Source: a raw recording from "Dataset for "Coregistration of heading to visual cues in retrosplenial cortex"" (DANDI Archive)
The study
The authors image calcium activity in posterior dysgranular retrosplenial cortex of awake head-fixed mice inside a round, air-floated chamber with visual cues on its wall, and ask how this cortex relates the sense of heading to visual landmarks.

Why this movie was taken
It is one of many recordings made to measure activity across headings; here a motor turns wall and floor around a male mouse (SKKS088). It uses the first of two wall-cue sets, swapped between recordings. This is the first rotation block, lit according to the protocol. Excitatory neurons express GCaMP6s (Slc17a7-Cre transgenic; brighter when calcium rises with firing). Single two-photon fluorescence panel, 1.09 µm per pixel, about 520 µm across. 150 frames, about 0.4 s apart, 0–59.6 s (timed at 10 raw frames/s as in the paper; the file states about 20). Heading starts at 109° and advances about 30° every 1.5 s; full turns end at 18.1, 36.1 and 54.1 s. Cue positions were not recorded. Each frame averages 4 raw frames; this is the first 600 of 7550, centrally cropped, downsized and lightly smoothed. Sideways motion was corrected, focus shifts and bleaching were not. Contrast is fixed; orientation may be rotated or mirrored. The clip was not chosen for its content and may be uneventful.

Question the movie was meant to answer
Does the activity of individual retrosplenial neurons vary with heading relative to the chamber as it turns, and if so, how?

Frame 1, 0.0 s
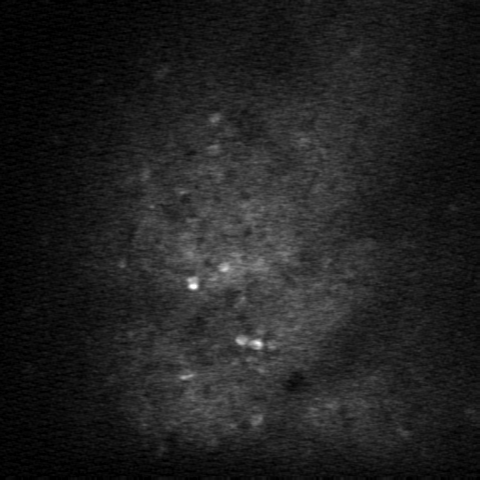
The excitatory neurons of posterior dysgranular retrosplenial cortex receive visual input and, from thalamic and parahippocampal partners, signals about head direction, so they are well placed to tie the sense of heading to landmarks. When such a neuron fires, calcium enters through voltage-gated channels and GCaMP6s brightens, then fades over a second or more. With the chamber turning at about 20°/s, a brief burst is therefore smeared across 30° of heading or more. Here the mouse's head stays fixed while the chamber turns. Vestibular signals of head rotation, which dominate angular-velocity signalling in mouse retrosplenial cortex [PMC8823706], are therefore absent, and any heading-locked firing would have to come from the cues, other sensory input from the turning floor, or the animal's own movement.

At 109°, only a handful of cells stand out: a tight pair of bright spots, a single cell near it, two adjacent bodies farther away and a few dimmer ones, most about 10–15 µm across, as expected for somata. A short bright streak is probably a stretch of dendrite. Most neurons merge into a diffuse glow of neuropil, consistent with sparse firing, while the dark gaps are probably vessels or unlabelled or quiet somata. One frame cannot separate active cells from those with high resting calcium or heavy indicator expression; repeated brightening at the same heading across turns would be the test.

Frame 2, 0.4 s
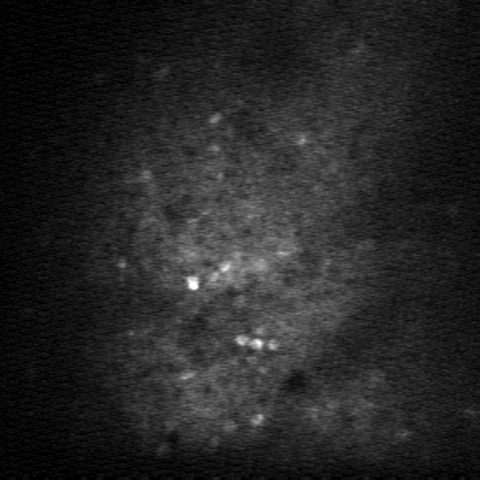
Activity is rising across the population while the chamber has turned less than 10°, so the gain says little about heading. A third soma beside the two adjacent bodies now stands out, making a row of three. The tight pair also brightens, as does a cell body farther along beyond the row. GCaMP6s can rise within a few hundred milliseconds of a short burst, so spiking and calcium entry in these cells would fit this speed.

The gain is broad: far more bright spots brighten than dim, and the diffuse neuropil, which sums many axons and dendrites, rises by about 14%. A rise in network drive as the turning starts, through arousal or the moving cues, would do this. A change in excitation or detected light at the start of the recording could too. A shift in depth is a weaker explanation, because the dark vessels and soma-sized gaps keep their pattern. Even so, bright somata are still few.

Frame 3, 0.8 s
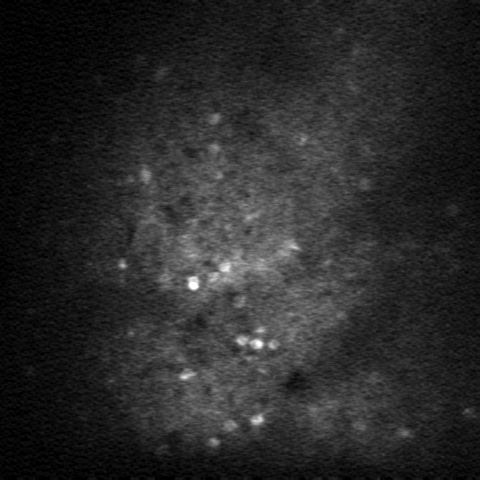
The population continues to brighten together, more as a shared rise in activity than as tissue moving into focus. The neuropil is now about a quarter brighter than at the start, and several widely separated somata gain with it: the cell beyond the row of three, its dimmer neighbours, a small body just above the row, and others near the field's edges. The third member of the row and a faint cell between it and the tight pair now show a rim around a darker centre, as expected when GCaMP6s fills cytoplasm but is excluded from the nucleus.

A return to focus should exchange one set of dark gaps and vessels for another, and these stay as they were. Arousal or visual motion as the chamber begins to turn could raise firing this widely; a drift in illumination at the start of recording cannot be excluded. The tight pair changes little and together spans only about 12 by 15 µm, so it may be one soma with an unusually bright part. Heading has moved only about 15°, so none of this speaks to tuning yet.

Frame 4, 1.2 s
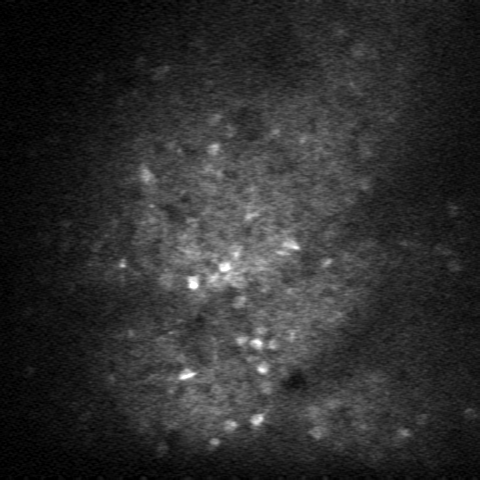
One soma just below the row of three now has the best case so far for a calcium transient. It goes from a faint smear to one of the brightest bodies in 0.4 s, far faster than the general rise around it. A short burst could drive GCaMP6s up this fast. The row's members lose at most about 15% in the same interval, which is no faster than indicator decay after earlier firing.

The wider rise also continues, with neuropil now about 40% above its starting level. The elongated streak beyond the row and the process-like pieces past the single cell brighten, as dendrites would if calcium entered them too, although a slight depth change could add to this. The single cell also brightens, while the tight pair stays bright.

The new soma is therefore probably firing. Heading is now about 132°, so only its return near this heading on later turns would suggest tuning.

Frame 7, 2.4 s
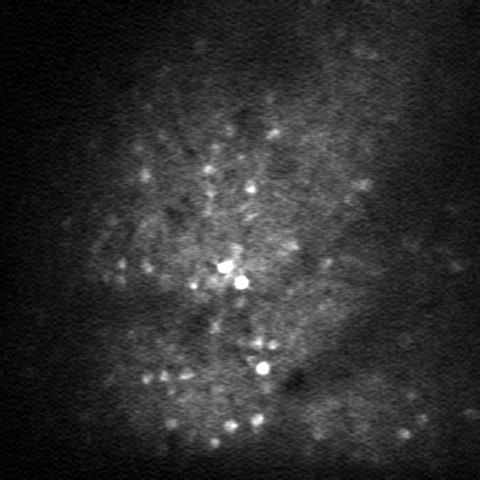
Three neurons now probably carry real calcium transients. The soma below the row of three climbs over the next two frames until it saturates the display, as sustained or repeated spiking would produce while GCaMP6s accumulates calcium signal. The single cell also brightens steadily, and a neighbour barely distinguishable at 1.2 s lights up by 1.6 s and saturates by 2.0 s. Clipping hides whether calcium is still climbing.

A smaller soma farther from the tight pair, beyond the single cell, brightens more gradually, and small bodies appear beside the elongated streak, probably also active. Meanwhile the tight pair shrinks to a small spot. Its signal falls smoothly, by half in about 2 s, so indicator decay after firing explains it well, with no need for a change of depth.

The chamber has turned steadily from about 132° to 155°, and the neighbour's onset falls near 140°. Many cells rise together, so arousal, movement or the start of the turning could explain it too; later turns must show whether it recurs.

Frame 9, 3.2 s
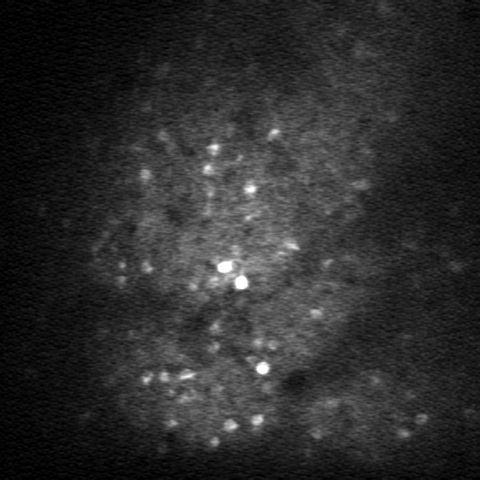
The three strongly active neurons keep their calcium high as the chamber turns through about 155–170°. The soma below the row, the single cell and its neighbour all still saturate the display at 3.2 s. Continued spiking could sustain this, but slow GCaMP6s decay from a large transient, hidden by clipping, would look the same. Their persistence therefore does not show that they fire at several headings.

Two other cells emerge only between 2.8 and 3.2 s: one beyond the smaller gradual soma, on the side away from the single cell, and one in a previously diffuse patch on the neighbour's far side. Both are candidates for short bursts near 165–170°. The row's first two bodies and the tight pair's remaining spot go on fading in place, as spent transients would. A distant soma shows a clear ring, its indicator filling the cytoplasm around the nucleus. Recurrence on later turns is needed before any of this can be called tuning.

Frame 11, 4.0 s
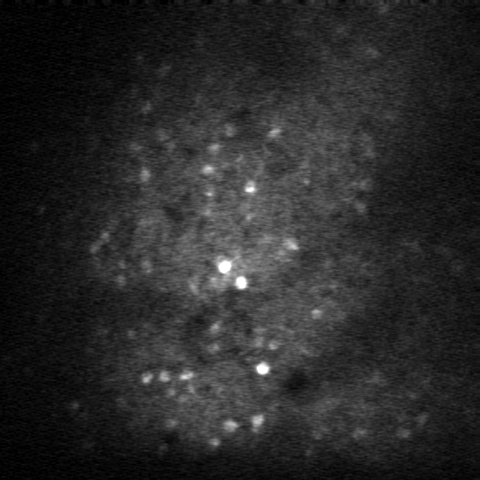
The three strongly active neurons stay calcium-loaded as the chamber turns from about 171° to 188°. All three still saturate the display at 4.0 s. The clipped areas of the two adjacent ones shrink slightly, and the more elongated one rounds up with a thin process emerging beside it. Slow GCaMP6s decay from a very high level could explain the shrinkage, but so could a depth change, and continued spiking is not excluded.

The smaller cells mostly lose signal. The small soma that had just peaked about 150 µm from the pair drops by half within 0.8 s, and most other bright spots weaken while neuropil declines slightly. If these were responses to heading, they were brief; the end of a shared burst would look the same.

A small depth shift remains possible, because the distant ringed soma fades while a process-like strand at the opposite edge sharpens. The elongated streak also becomes rounder and soma-sized, so calling it dendrite was premature.

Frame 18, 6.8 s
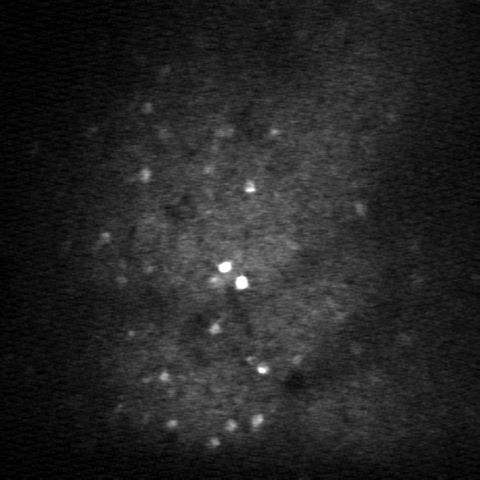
One of the three strongly active neurons is finally losing calcium signal, while the two adjacent ones stay saturated as the chamber turns from about 190° to 245°. The isolated neuron's clipped core holds until about 6.0 s, then shrinks to a spot by 6.8 s, as slow GCaMP6s decay after firing stops or slackens would produce. The spot lies at one edge of the soma, so its indicator signal is uneven. A small ring-like body is visible right beside it, perhaps only because the glare has gone. Of the two, one stays broadly clipped with no clear decay.

In the row of small somata, the middle cell brightens at 4.8 s, near 205°, and has weakened by 6.8 s while its neighbours decline. A soma near the field's edge follows a similar course. Both are candidate brief bursts, worth checking near 200° next turn. The diffuse neuropil also dims, and many scattered cells fade, so falling background activity, slow depth drift or bleaching remain possible.

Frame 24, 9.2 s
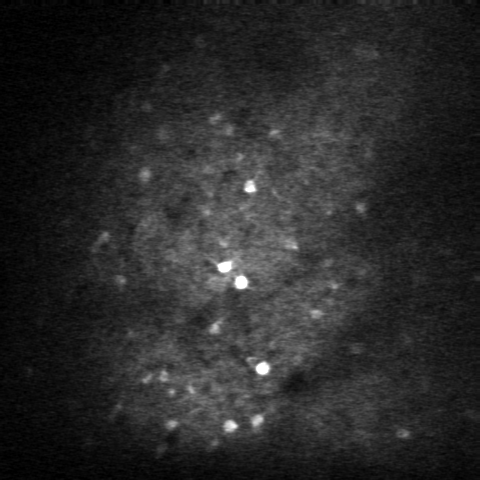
The isolated strongly active neuron has probably begun a second burst. Its calcium signal falls to a small bright spot at 7.6 s, near 260°, then grows from 8.0 s until the whole soma saturates again at 9.2 s. The ring-like body beside it changes little as this happens, so renewed spiking explains the rise better than focus alone. Because its first rise began near 130°, it has now been active at two well-separated headings in one turn. That argues against a single narrow heading preference, although arousal or movement could drive either burst.

The middle soma of the small row farther from the adjacent pair fades until about 7.6 s, then brightens strongly by 8.8 s, in step with the isolated cell, so the two may share a drive. The tight pair stays dark: its signal decayed over the first 5 s and has not returned. The adjacent pair stays saturated.

Thin processes sharpen beside the pair and small somata emerge elsewhere while others fade. These rises need to recur near 270° on later turns.

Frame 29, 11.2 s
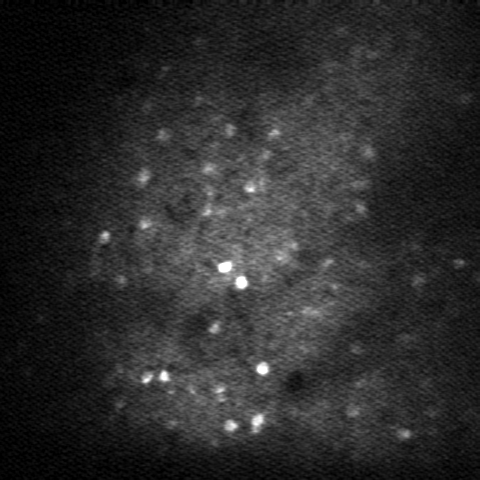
A pair of neighbouring neurons, about 20 µm apart and roughly 110–125 µm to one side of the isolated strongly active cell, has probably begun firing. Both brighten in step from about 9.2 s, near 290°, and are still rising or high at 11.2 s, near 333°. GCaMP6s accumulating over repeated spikes would give such a climb. The same two small bodies brightened at about 2 s, so heading near 290° is not their only occasion for firing. A soma beyond the isolated cell, away from the adjacent saturated pair, also gains signal, with a second small body appearing against it.

Other cells rise in the same two seconds, including a small triangular soma beyond the pair, and neuropil stays slightly above its earlier trough. A shared increase in activity, as with arousal or movement, could recruit them. Slow depth drift may contribute to the faintest of them.

The three strongly active neurons remain saturated but their clipped areas shrink slightly, consistent with slow calcium decay or drift. Their activity thus continues to span several headings.

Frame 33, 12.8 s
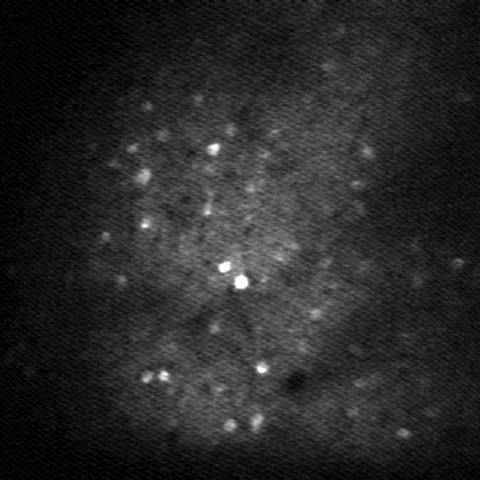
A neuron about 130–150 µm from the saturated pair has probably fired a burst. Its calcium signal is low at 11.2 s, begins to climb by 11.6 s and reaches near saturation by 12.8 s, while nearby somata fade or hold steady. Focus alone would therefore explain it poorly. The climb spans about 340° to 5°, so this cell is worth checking there next turn. It is not new, however: it is the small soma that flared at 3.2 s, near 170°, so it has now fired at nearly opposite headings within one turn.

The adjacent saturated pair now diverges: one neuron's clipped area enlarges at 11.6 s and stays large, suggesting renewed spiking, whereas its partner's has shrunk by 12.8 s. Their calcium is thus not strictly coupled.

The isolated cell and the soma beyond it lose signal, as firing that slackens would produce. The two neurons that brightened together dim only modestly and unevenly, one of them recovering at 12.8 s, as slow indicator decay and some further spiking would give.

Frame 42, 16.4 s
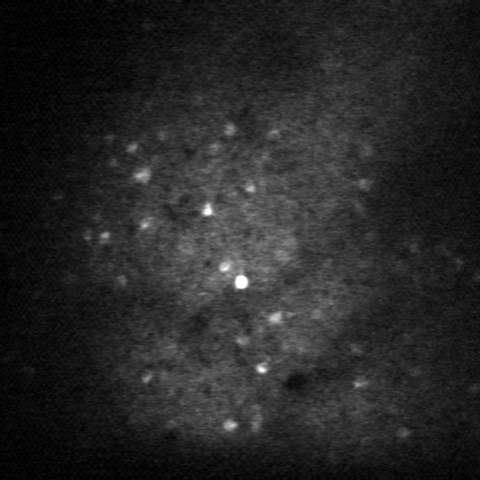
Firing passes to other neurons as the chamber turns from 5° to about 80°. A triangular neuron between the saturated pair and the cell that fired near 349° reaches its highest calcium at 14.4 s, near 37°, after an uneven climb that began at about 10.8 s, and then declines slowly. Its shape and the short process at its apex suggest a pyramidal cell. Its burst overlaps that of the 349° cell, which fades progressively from 14.0 s until barely visible at 16.4 s, as GCaMP6s would after a burst ends.

On the opposite side of the saturated pair, two somata brighten together from about 13.2–13.6 s, near 15–20°. One, about 60 µm from the persistently clipped cell, is the first member of the row of three seen at the start; it peaks by 14.8 s and fades. The other, about 55 µm away with a fine process beside it, peaks near 15.6 s and lasts longer. Both are worth checking at this heading next turn.

Within the saturated pair, the partner falls below saturation by 16.4 s, probably as firing slackens. The other remains clipped. The isolated cell decays slowly.

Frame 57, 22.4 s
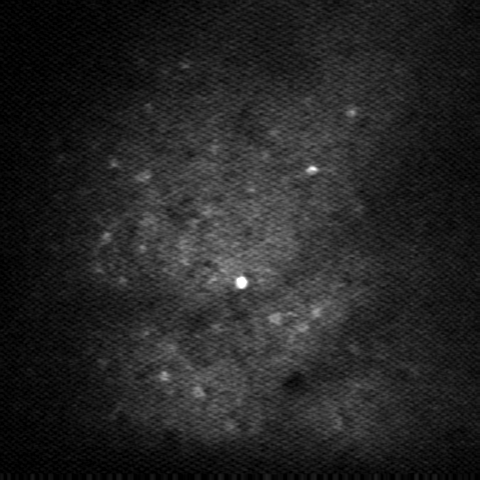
The second turn, which begins at 18.1 s, gives the first test of recurrence, and the strongest early responders fail it. The isolated neuron, which rose near 130° on the first turn, instead fades steadily and is weak by 20.4 s. The dimmer member of the saturated pair also sinks into the neuropil, while the other stays clipped, so continued spiking or unusually high baseline calcium is possible. This weakens heading as the cause of those initial rises.

Some weaker cells do better. As the triangular cell decays slowly, a soma about 50 µm from it rises at 18.4 s, near 117°, and peaks at 19.2 s, near 133°. It is the gradually brightening soma that rose from about 1.6 s, near 139°, on the first turn. A small soma beside the one below the pair brightens at 20.4 s, near 157°, as it did at about 165° a turn earlier. Both were also active at other headings, so this is suggestive only. A second small body beside it peaks at 20.8 s.

A distant soma, faint at 21.6 s, nears saturation by 22.4 s, near 197°, probably from a burst. The broad dimming of neuropil and somata suggests falling activity, perhaps with slow depth drift.

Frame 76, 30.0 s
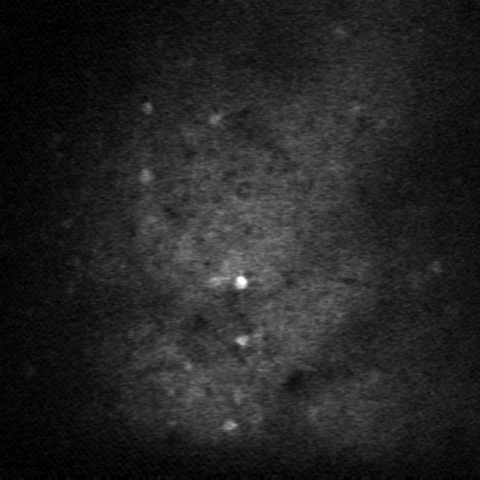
Neurons fire in partly overlapping bursts as the chamber turns from about 200° to 350° on its second turn. The soma about 60 µm from the persistently saturated cell appears at 23.2 s, near 214°, saturates by 24.8 s and dims from about 28.4 s, as repeated spiking followed by slow GCaMP6s decay would produce. It is the cell that rose near 20° on the first turn, so it is not silent at the opposite heading. A more distant cell peaks at 26.0 s, near 270°; it also brightened modestly near 265° a turn earlier, a possible recurrence. The soma that flared at 22.4 s fades meanwhile.

The persistent neuron's clipped area almost vanishes by 24.4 s, is back at 24.8 s and grows to about 28 s before shrinking again. This makes a fixed high baseline unlikely as the whole explanation and probably reflects renewed firing near 246°.

The close pair active near 290–333° on the first turn stays dark, which weakens heading tuning for those two, though a slow loss of focus could hide them.

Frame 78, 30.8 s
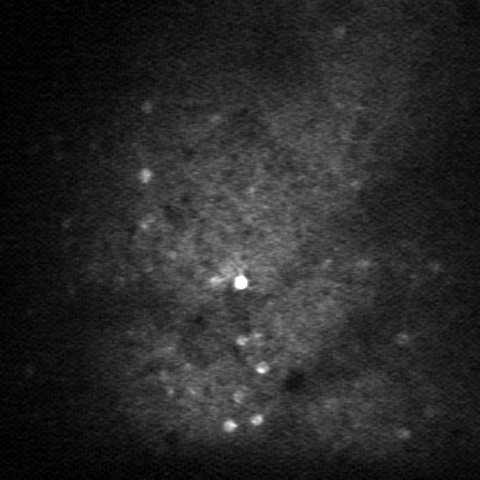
Several neurons on one side of the persistently bright cell probably begin firing together as heading passes about 350° to 5°. The soma about 95 µm from that cell is indistinct at 30.0 s, appears at 30.4 s and is bright by 30.8 s. It sits exactly where the isolated neuron of the first turn did, so that cell is active again, at a heading away from its earlier onsets near 130° and 265°. Farther out, one member of a pair about 30 µm apart brightens first and then eases, while its partner goes from a faint ring to a bright body. The persistent cell's clipped area also grows, suggesting renewed spiking.

Neuropil rises by about a tenth at the same time, and several cells on the other side brighten modestly. The dark vessels and soma-sized gaps keep their pattern, so a shared increase in drive explains the event better than a change of depth. Visual input at this heading could supply it, but arousal or movement could too.

The first-turn 349° candidate stays dark, so it does not recur here.

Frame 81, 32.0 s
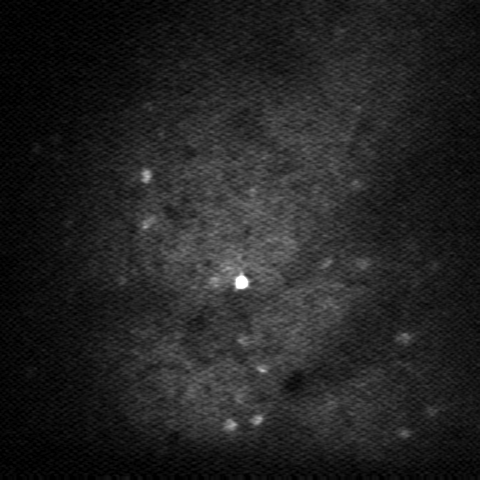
The shared burst that began near 350° is already subsiding, before heading has passed 30°. The soma about 95 µm from the persistent cell holds until about 31.2 s, then shrinks from a rounded body to a small crescent by 32.0 s. One member of the pair farther out weakens from 31.2 s and its partner follows. Most bright somata dim together and neuropil returns to its earlier level, as when a brief common drive ends.

The fall is no faster than other declines in this movie, which halve in about 1.2–4 s, so GCaMP6s decay after a short burst suffices. The crescent is the brighter edge of this soma, left visible at other times too when its calcium is low, so it need not mean that the focal plane has moved.

The persistent neuron stays saturated, with a short process now visible at its edge, so its calcium probably remains high. No neuron clearly starts a new burst by about 28°.

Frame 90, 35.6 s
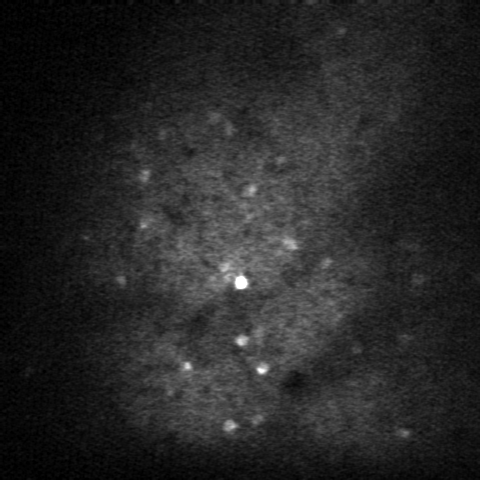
Two neurons begin bursts near 36°. The soma about 60 µm from the persistent cell and a small angular one about 110 µm away both brighten by 32.4–32.8 s, peak around 34.4–34.8 s, near 80°, then weaken by 35.6 s. Repeated spikes followed by GCaMP6s decay would fit, since most neighbours stay steady or dim. The nearer soma is the one that rose near 21° on the first turn, making it the best candidate so far for recurrence. It also saturated near 214–246° this turn, which argues against one narrow preference.

The soma about 95 µm away, reduced to a crescent, nearly vanishes by 34.4 s, then is strongly bright from 34.8 s, near 85°. It brightens first along the same edge and fills out in place, so this is probably a fresh burst. As the isolated neuron of the first turn, it has now risen near 130°, 265°, 350° and 85°, a poor match to any single heading.

Several faint somata emerge by 35.6 s, including the one that rose near 117–139° earlier. The persistent neuron stays saturated throughout, showing no heading dependence here.

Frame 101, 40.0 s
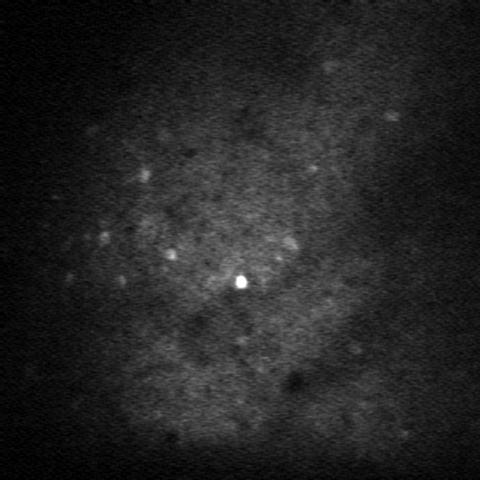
Firing passes to different neurons as the third turn begins near 36.1 s. The somata about 60, 95 and 110 µm from the persistent cell, all on one side of it, fade in place at different rates. The smallest is mostly gone by 37.6 s and the one 95 µm away by 38.8 s. This resembles GCaMP6s decay after bursts end, and supports a real burst in the 95 µm cell near 85°.

On the opposite side, a soma about 80 µm away is almost absent at 36.4 s but bright by 37.2 s, near 133°. An angular soma about 65 µm away peaks by 37.6 s, then fades by 40.0 s, and a distant one peaks near 38.4 s. These are probably new bursts, though the 80 µm cell dips at 38.8 s before recovering. The soma that rose near 139° and 117° on earlier turns is also moderately bright until about 37.6 s, more weakly than before.

From 109° to 189°, only the persistent cell saturates. The three-cell activation of the first turn again fails to recur, further weakening heading as its cause.

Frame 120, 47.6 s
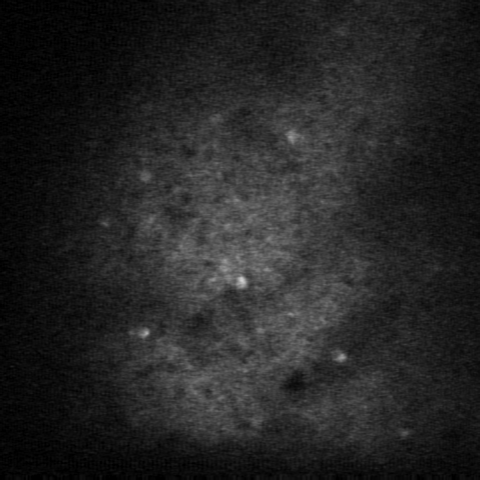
The persistently active neuron is finally losing its high calcium, probably because its firing has slackened. Its clipped area starts to shrink after 44.0 s but a clipped core remains until about 46.4 s; by 47.6 s, near 343°, it is a modest, unsaturated soma. It was clipped near 310–340° on both earlier turns, so heading alone explains the fall poorly. The gradual loss suits GCaMP6s decay.

Its partner from the first turn, about 25 µm away, brightens by 43.6–44.4 s, peaks near 44.8 s and fades while the persistent cell declines, so the two are not locked together.

Near 200°, two groups respond. A neuron about 165 µm away rises at 40.8 s and peaks at 41.6 s, next to a small companion that leads it. On the opposite side, the distant soma that flared near 197° a turn earlier brightens again by 40.8 s, near 206°, weaker but in the same place. That is a clear two-turn recurrence, though it was silent here on the first turn.

By 47.6 s, three widely separated somata emerge, one of them faintly visible from 45.2 s. These may be bursts that began near 320°.

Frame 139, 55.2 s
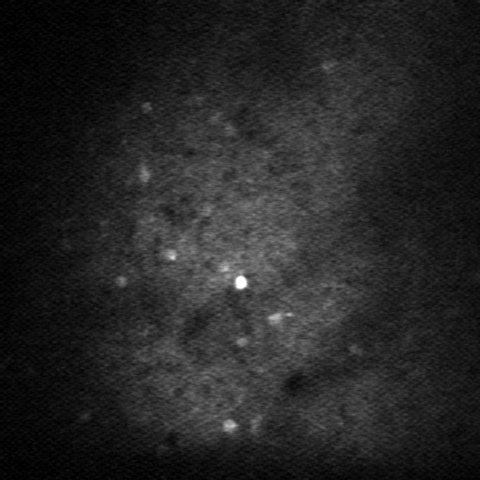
The persistent neuron has probably started a new burst. Its calcium falls almost to neuropil level at 49.2 s, saturates by 50.0 s, near 30°, and stays clipped through 55.2 s. Spiking explains this better than refocusing, since the three widely separated somata from 47.6 s fade meanwhile. Its earlier saturation across many headings argues against narrow tuning.

The soma about 60 µm away rises at 49.2 s, near 14°, peaks at 50.8 s and decays through 55.2 s. It is the same cell that rose near 21° on the first turn and 36° on the second, so it has now fired in this part of all three turns. This is the best recurrence in the movie, though the cell also fired near 214°. The triangular neuron of the first turn, on the other side of the persistent cell, stays dim. Other cells rise with the burst, one far on that side and one beyond the 95 µm site, so a shared drive is a rival to heading.

The neuron about 55 µm from the persistent cell follows by 52.4 s, near 79°, then fades. The 80 µm cell appears by 55.2 s, near 134°.

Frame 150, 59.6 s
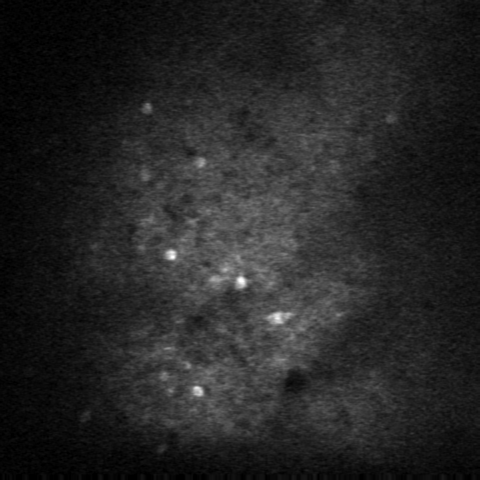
The neuron about 80 µm from the persistent cell is probably bursting. Its calcium rises at 55.2 s, near 134°, saturates by about 56.0 s and slowly declines from about 58 s while the persistent cell also falls almost below clipping. Most other somata dim as it rises, so focus alone fits poorly. It is the cell that brightened near 117–133° a turn earlier, making it another recurrence candidate, though it was silent there on the first two turns.

The 55 µm neuron, which had faded by 57 s, abruptly returns at 59.2 s, near 216°. A soma about 125 µm away, small bodies beside it and a distant cell appear by 59.6 s too. Shared drive could recruit them, but so could movement. The 55 µm cell has also risen near 13°, 149° and 79°, so its bursts do not suggest one narrow preference. The distant soma that flared near 200° on the last two turns stays dark.

Over just over three turns, firing is sparse and shifts between cells. One cell fired near 15–35° on every turn, but most bursts did not return to their heading, so tuning is not established.

